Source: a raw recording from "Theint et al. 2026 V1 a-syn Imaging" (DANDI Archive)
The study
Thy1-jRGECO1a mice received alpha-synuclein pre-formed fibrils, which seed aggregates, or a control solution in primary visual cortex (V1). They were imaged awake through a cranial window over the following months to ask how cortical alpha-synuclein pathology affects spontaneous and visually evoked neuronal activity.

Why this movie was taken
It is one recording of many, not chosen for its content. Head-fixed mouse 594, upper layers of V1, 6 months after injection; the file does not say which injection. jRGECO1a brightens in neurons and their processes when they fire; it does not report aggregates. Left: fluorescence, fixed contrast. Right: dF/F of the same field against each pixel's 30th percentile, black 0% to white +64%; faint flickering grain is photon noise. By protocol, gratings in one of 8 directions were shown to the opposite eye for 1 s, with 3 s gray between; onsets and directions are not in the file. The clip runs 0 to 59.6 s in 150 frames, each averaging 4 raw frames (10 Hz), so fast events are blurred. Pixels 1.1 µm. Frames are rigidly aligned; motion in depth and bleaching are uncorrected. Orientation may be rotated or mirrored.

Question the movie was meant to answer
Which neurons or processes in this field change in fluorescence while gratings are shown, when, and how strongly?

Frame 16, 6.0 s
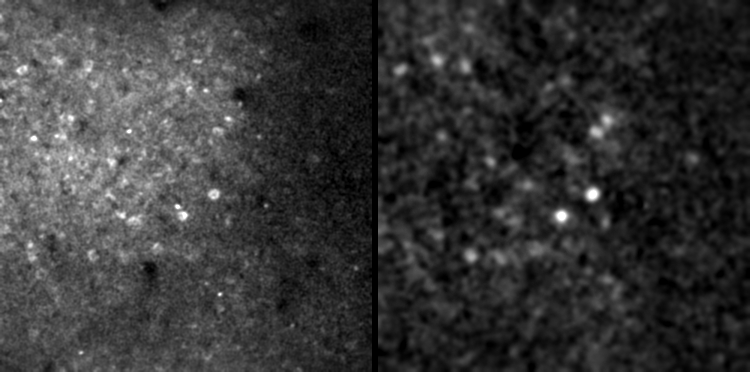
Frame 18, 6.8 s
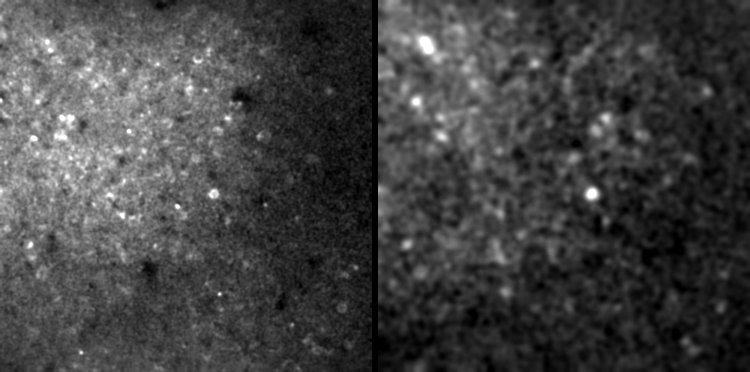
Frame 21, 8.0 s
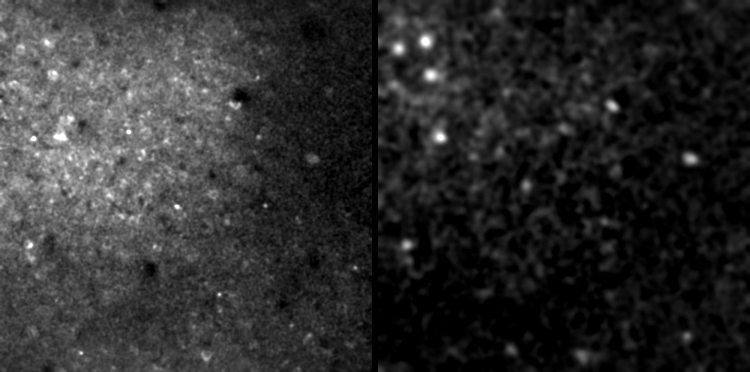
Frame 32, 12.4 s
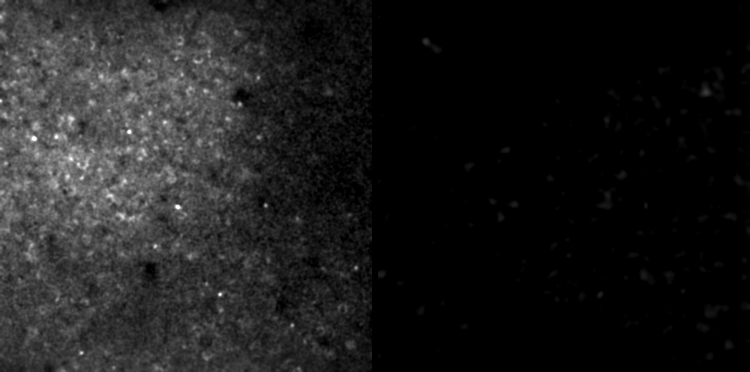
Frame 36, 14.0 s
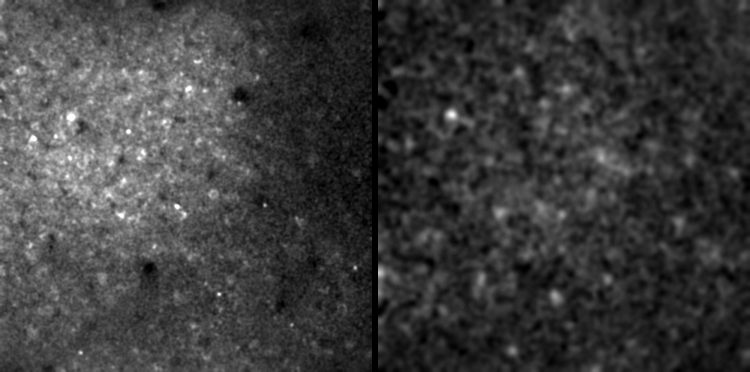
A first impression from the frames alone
One neuron fires at almost the same point of the 4 s cycle eight times, and three of its events recur about 32 s later. Seen and noted: this soma position brightens at 1.6, 6.0 (plateau to 7.6), 13.6, 18.4, 33.2-33.6, 46.0-46.4, 50.0 and 58.4 s. The 1.6 s event, which the notes did not link to this cell, sits at the same place. Modulo 4 s, every onset or peak falls between 1.2 and 2.4 s. Three pairs are about 32 s apart: 1.6/33.6, 13.6/45.6-46.0 and 18.4/50.0. Inference: this is a better example of visual drive than the inner-edge cell named in the summary. It would answer several of the eight directions, so it would be broadly tuned. The long 6.0-7.6 s plateau has no obvious counterpart near 38 s, so the same stimulus slot may give a very strong response once and none the next time.

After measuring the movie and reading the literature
Neuron tends to follow the 4-second grating cycle
One mouse visual-cortex neuron tends to brighten at the same point of the 4-second grating cycle, as do 23 of 56 active spots in its field, so it is probably an ordinary visual response; the claimed 32-second repeat is no better than chance.

The decisive test, alignment to the stimulus log, cannot be run: onsets and directions are not in the file. What can be seen is one soma.

The neuron is real: a ring-shaped cell body that flashes at one position. All eight listed brightenings are there, and the 1.6 s event belongs to the same cell. The longest, 6.0-7.6 s, is a plateau of 60-94% above baseline; nothing happens at 38.0 s.

Its strong events cluster. Seven of seven onsets above 0.35 lie 1.2-2.4 s into an arbitrary 4 s cycle. A test without event picking gives p about 0.01, survives changes in neuropil correction and loss of the plateau, and fails at the other cycle lengths tried from 2 to 6 s. But weaker rises fall at other phases (0.8, 11.2, 23.2 s), so phase is a tendency.

One cell at p 0.01, picked from a field of 56, means little alone. Visual drive is likely because 23 of 56 active spots here lock to 4 s, against 2.8 expected and at most 15 when all are shuffled together. Four of four other grating movies show such locking (15/35 to 34/55 spots); the one spontaneous movie does not (2/115). This also argues against the averaging, alignment or excerpting, which were the same in the spontaneous movie.

Several measurements go the other way. Cell-free background spots lock too, 16 of 60 here, so cells beat background only marginally in this movie (p 0.074). Locked spots here do not share a phase (R 0.20), and whole-field phases across grating movies agree only suggestively (p 0.065). The whole-field lock is weak, with a stronger period at 3.42 s. Grating-linked movement, arousal or neuropil therefore remains a rival. This cell ranks 16th of 56, so it is not a standout.

The 32 s recurrence does not hold. Three pairs against 1.9 expected has an 18% chance; a 12 s lag gives four. The trace correlates better at 39.6 s. Population patterns do not repeat after eight cycles in any of five grating movies. The test would have caught a fixed order in reliable cells (60/60 simulations), less surely in unreliable ones (39-56/60). 'Broad tuning' and 'the same stimulus failed' are untested.

The nearest opened paper already shows grating responses of similar size in about half of V1 cells in this mouse line, and strong trial variability in V1 is known. Nothing new is left. The source paper could not be opened. Injection status is unknown, so nothing here bears on alpha-synuclein.

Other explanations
1. Chance clustering in a selected cell, in a field that is stimulus-locked overall: about 15%. For: selection, off-phase events, p only 0.01. Against: joint excess in the field, absence in the spontaneous movie.
2. Grating-locked movement, arousal or diffuse neuropil as the main driver: about 9%. For: background locks in grating movies (16/60, 20/60, 13/60, 11/60, 28/60) but not in the spontaneous one (2/60), so a diffuse grating-linked signal exists; plateau coincides with a whole-field rise of up to 15%, trace-field correlation 0.42. Against: soma changes of 40-94% at a fixed place; same p at neuropil weights 0-1.3. Two static dots do not lock (p 0.22, 0.40), but the nearer one is display-saturated and so a poor control. Running, pupil and depth motion are not in the file.
3. Processing, light leak, duplicate frames or neighbour bleed: about 1%. Against: ring-shaped signal, no duplicate frames, the same processing gives no lock in the spontaneous movie.
4. Fixed eight-direction order repeating at 32 s (a separate question, not part of the sum above): about 10%. Against: lag-8 population correlation -0.03, p 0.33, and none in the four other grating movies. A positive control detects a fixed order in 60/60 simulations for reliable cells, but 39/60 to 56/60 for cells responding half the time, so weak repetition from unreliable cells is not excluded.

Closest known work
Nearest: PMC6181368 (opened): Thy1-jRGECO1a mice, eight grating directions, two-photon V1; tuned responses with single trials shown, 52% of cells responsive, 75th-percentile dF/F 95%. Same indicator, area and stimulus type; differs in anaesthesia, 29 Hz imaging, known stimulus times and no fibril injection. Nothing new is left beyond one more example.
PMC4040453 (opened): mouse V1, eight directions, 10 repeats; mean Fano factor 1.39, i.e. marked trial-to-trial variability, which covers a response on one cycle and none on another; differs in dye and anaesthesia.
PMC8643497 (opened): fibril-seeded mice, awake two-photon imaging of somatosensory cortex, raised spontaneous and whisking-linked activity; no gratings.
PMC6448874 (opened): test-retest of V1 grating responses; background.
PMC7018721 (not opened; abstract): sparse, variable V1 responses to natural images.

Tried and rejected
Circular shifts of the whole trace, as first suggested, leave the strength of a 4 s fold unchanged, so blocks were rotated individually. Population onset counts in the main movie showed no lock (R 0.03). The trial-correlation search for a repeated direction order found none and was then given a positive control. Background ROIs lock above chance in every grating movie, so per-ROI counts include a diffuse grating-linked signal. Cells exceed background clearly in three grating movies (Fisher p 0.0005-0.014) and only marginally in the main movie and the 1-month movie (0.074 each).

